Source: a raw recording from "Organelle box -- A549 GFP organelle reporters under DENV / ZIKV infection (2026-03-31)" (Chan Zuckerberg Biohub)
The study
Live A549 human lung adenocarcinoma cells, each well carrying one GFP-tagged organelle marker, were imaged in 3D every 6 h on a spinning-disk confocal under four conditions: two uninfected replicate wells, Dengue virus and Zika virus. For this marker there are 18 uninfected, 9 Dengue and 9 Zika fields; fields of one well may overlap and are not independent replicates.

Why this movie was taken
It is one uninfected control field, for comparison with infected wells filmed with the same layout, scale, frame spacing and fixed contrast. It was not chosen for what it shows. Left: GFP-tagged SEC61B, marking endoplasmic reticulum, as a maximum projection that may not span the cells' whole depth; gamma 0.7, and the brightest parts can saturate. Right: label-free phase of the same field, one plane. Scale 0.352 µm per pixel, so each panel is about 210 µm wide. Only 4 frames, at 0, 6, 12 and 18 h after the first; cells can move, divide or detach unseen between them. No virus was added here. Bleaching, drift and focus were not corrected. The predicted nucleus and membrane channels are not shown.

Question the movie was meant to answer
Without virus, do the number, shape and arrangement of the cells, and the brightness and distribution of the SEC61B signal, change over 18 h, and if so how?

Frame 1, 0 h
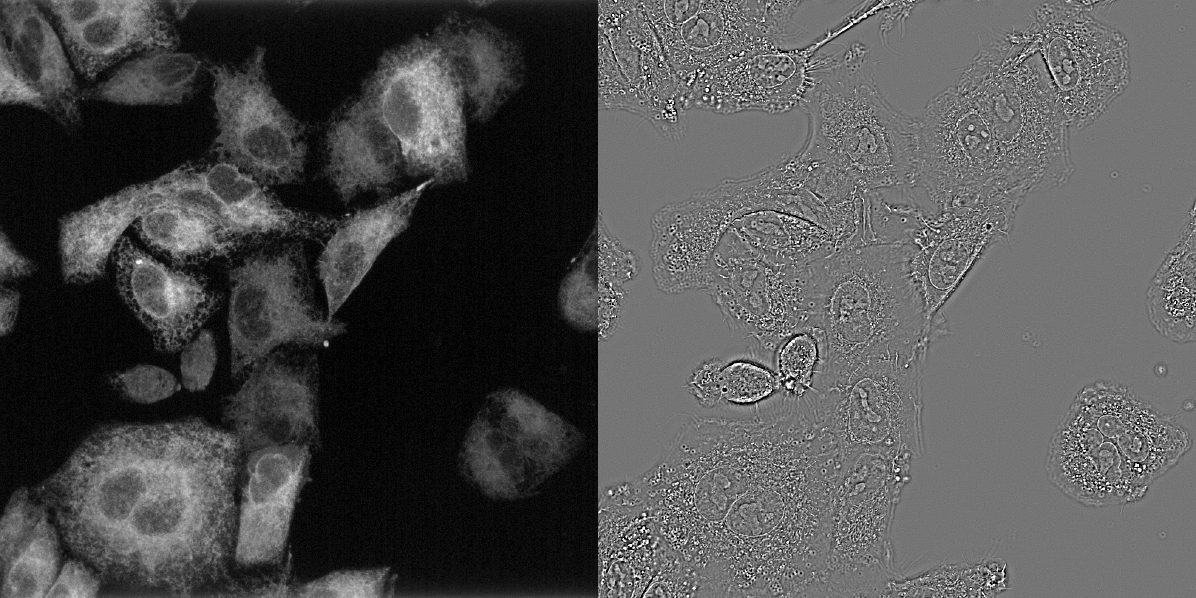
SEC61B is a tail-anchored subunit of the Sec61 translocon, the channel that feeds new secretory and membrane proteins into the endoplasmic reticulum. Its GFP tag therefore outlines one continuous membrane system: nuclear envelope, dense perinuclear ER and peripheral tubules. Dengue and Zika are known to remodel this membrane into replication sites. These uninfected A549 cells show what growth, migration and division do to the ER without virus.

The cells are attached, well spread and subconfluent, forming a loose chain of contacts with open substrate to move into. Their ER looks ordinary: SEC61B rims the nuclei, is densest beside them, and opens into a lacy network where the cytoplasm thins, clearest in the cells at the centre of the cluster. Signal differs severalfold between neighbours, probably through differences in expression and cell thickness, so brightness alone would be a poor sign of infection. Phase shows nucleoli within intact nuclei and granular cytoplasm, probably vesicles and lipid droplets.

Two small, compact cells lie nearly touching, with a small SEC61B-positive knob between them. They are probably daughters of a recent division, though poorly attached cells could look similar. The very large cell nearby holds two closely apposed nuclei, suggesting an earlier failed cytokinesis or fusion.

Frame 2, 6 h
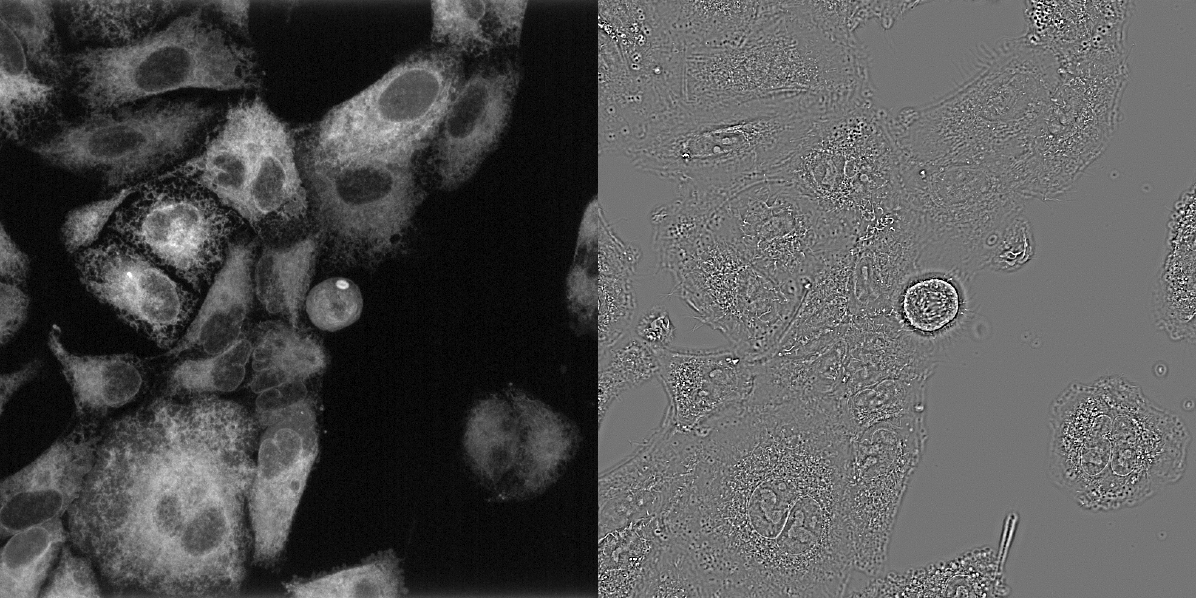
The uninfected cells have kept migrating and spreading, raising cover from about 58 to 67% of the field, so the cluster is rearranged and more crowded at its centre while its ER stays ordinary. The two compact cells are gone; flatter cells with clear nuclear rims lie nearby, probably the same pair respread, which favours recent division over poor attachment. Two lacy-ER cells now lie side by side, their peripheral tubules more exposed as the overlying neighbour moved off. That neighbour probably became the cell with two nuclear profiles, still joined by a thin strand to a trailing lobe.

At the cluster's free edge, a cell has rounded up to about 20 µm near where the spindle-shaped cell lay. SEC61B fills it in curved layers around a darker centre without a distinct nuclear rim. This suggests mitosis, when the envelope merges into the ER, but detachment or death could look similar. Its bright oval body, about 5 by 3.5 µm and only slightly dimmer inside, may be a membrane whorl, which overexpressed ER proteins can induce without virus [PMC2737311], or the spindle cell's bright tip drawn in.

The large cell remains binucleate, though ER now partly veils one nucleus. The isolated island has stayed in place and shows two nuclei in phase and two SEC61B lobes parted by a thin seam, so it is probably a touching pair.

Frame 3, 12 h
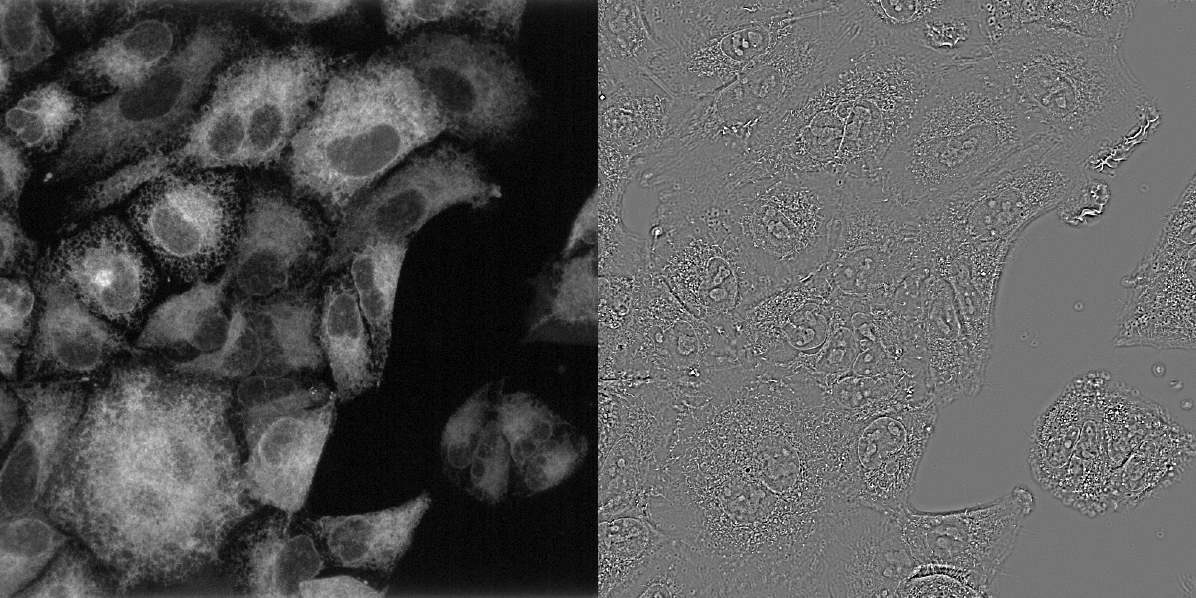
The uninfected cells are closing up into a more continuous sheet through spreading, migration and probably division, and now cover about 80% of the field; open substrate near the binucleate cell is filled, while a free edge remains. The rounded cell is gone, and two narrow cells of similar size lie side by side near its place, each with a rimmed nucleus. They are probably its daughters, which favours mitosis over death, though the division went unseen. Neither carries the bright oval body, so that structure was lost or dispersed.

The isolated island, a pair at 6 h, now shows four SEC61B-filled lobes parted by clefts, each with a rimmed, partly lobulated nuclear profile. Both cells have probably divided, within one 6 h interval, although cells hidden by overlap earlier cannot be excluded.

The two lacy-ER cells keep polygonal tubule networks around dense perinuclear ER and footprints near 1,000 µm². In one, the bright spot of about 2 µm is now a patch of about 5 µm beside the nucleus, perhaps stacked membrane or thicker cytoplasm; since no virus is present, a single such patch cannot indicate infection.

The migrating cell keeps two nuclei in shared ER. The large cell's two nuclei stay distinct in phase, but ER signal now covers both.

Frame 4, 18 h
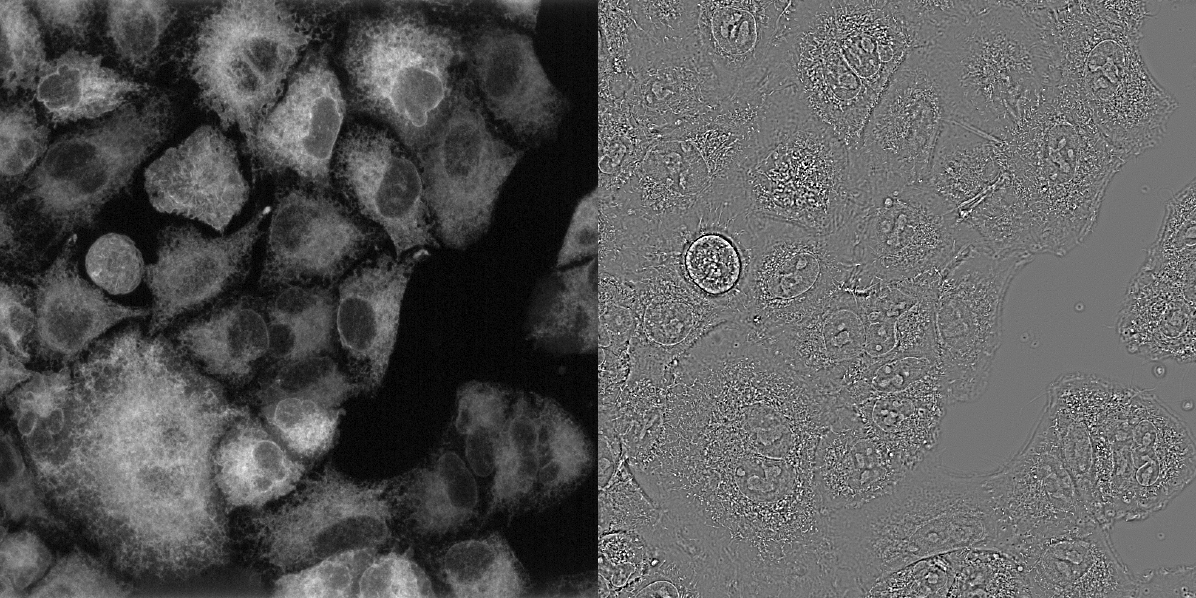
The uninfected sheet keeps closing by spreading and migration, now covering about 86% of the field. The island, four lobes at 12 h, is now joined to the sheet by flattened cells, leaving a smaller bay of open substrate. Two compact cells with similarly strong SEC61B signal occupy the place of one bright cell beside the large binucleate cell, probably after an unseen division.

The two lacy-ER cells appear to have withdrawn their peripheral networks, if position identifies them correctly. One is probably now the sphere, about 20 µm across, with a bright phase rim and no clear nuclear envelope; its small SEC61B spot could be a remnant of the earlier patch. Mitotic rounding is likely, but detachment or death cannot be excluded. The other is more angular, with coarse ER across its face. It shows no SEC61B rim and, in the single phase plane, no nuclear outline or nucleoli, so it may be entering mitosis, though ER lying over an out-of-focus nucleus would look similar.

Elsewhere, nuclear rims and reticular ER persist, with no field-wide brightening. Over 18 h, crowding and individual shape changes alter ER appearance without virus, so infection effects must exceed this variation.

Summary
A549 cells carry one continuous ER, and GFP-SEC61B outlines it as nuclear envelope, dense perinuclear ER and peripheral tubules. Its appearance follows cell shape: tubules separate where cytoplasm is thin and crowd together where a cell contracts or rounds. At 0 h the uninfected cells formed a loose, subconfluent cluster, including two compact, touching cells, probably recent daughters. By 6 h these had apparently respread, neighbours had rearranged, and one edge cell had rounded with no distinct nuclear rim. By 12 h two narrow cells with rimmed nuclei lay near its former place, which favours mitosis, and an isolated pair had become four lobes with nuclei, probably by two more divisions; none was caught. By 18 h flattened cells joined that island to the sheet. A compact pair lay where one bright cell had been, and the two lacy-ER cells had apparently withdrawn their networks, one into a sphere. A large binucleate cell persisted throughout.

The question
Largely answered for this field. Without virus, cells become more numerous and crowded: by eye, from about 29 to 44 in view, counting cells cut by the border, through probable divisions and perhaps immigration (0 versus 18 h). Cell cover rises from about 58 to 67, 80 and 86% of the field; three other uninfected fields also fill in. Individual cells spread, narrow or round (6 and 18 h). SEC61B distribution changes strongly within some cells, but nuclear rims and reticular ER persist in most. Brightness varies severalfold between cells, yet mean signal over covered area stays within about 6% of its 0 h value; in the other uninfected fields it is flat or falls by up to about 13%. For contrast, one Dengue-well and one Zika-well field gain many bright patches by 12–18 h, often beside nuclei, which none of the four uninfected fields does. Flavivirus infection is known to concentrate ER beside the nucleus [PMC10754076], though no channel here reports infection. Six-hour gaps prevent division rates, and uncorrected bleaching and focus could hide a small intensity trend. Fields of one well are not independent.

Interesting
1. The large cell keeps two nuclei for 18 h in phase, yet their SEC61B rims, clear at 0 h, become veiled, one partly at 6 h and both by 12–18 h. Signal over the nuclei rises from about 0.74 to 0.8–0.9 of that around them, while neighbours keep clear rims. ER may pile over the nuclei as neighbours crowd the cell, but a changed projection depth could explain it. Moderately sure of the change, unsure of the cause. Full z-stacks and DNA content would test this and polyploidy.

2. One lacy cell holds a bright SEC61B spot at 0–6 h and a broader patch at 12 h; a different, rounded cell has a bright oval body at 6 h. These may be stacked ER induced by the tagged protein, but such stacks also occur in untransfected cells and with monomeric tags on another ER protein [PMC2737311]. The oval body might instead be a retracted cell tip. Low confidence. Correlative electron microscopy and untagged cells would test it.

3. Neighbours may divide together. The isolated pair apparently became four between 6 and 12 h, and the two adjacent lacy cells apparently lost their networks between 12 and 18 h. Sister cells with matched cycles could do this; shared stress or coincidence could too. Low confidence. Imaging every 10 minutes with chromatin and death markers, plus lineage tracking, would distinguish these.

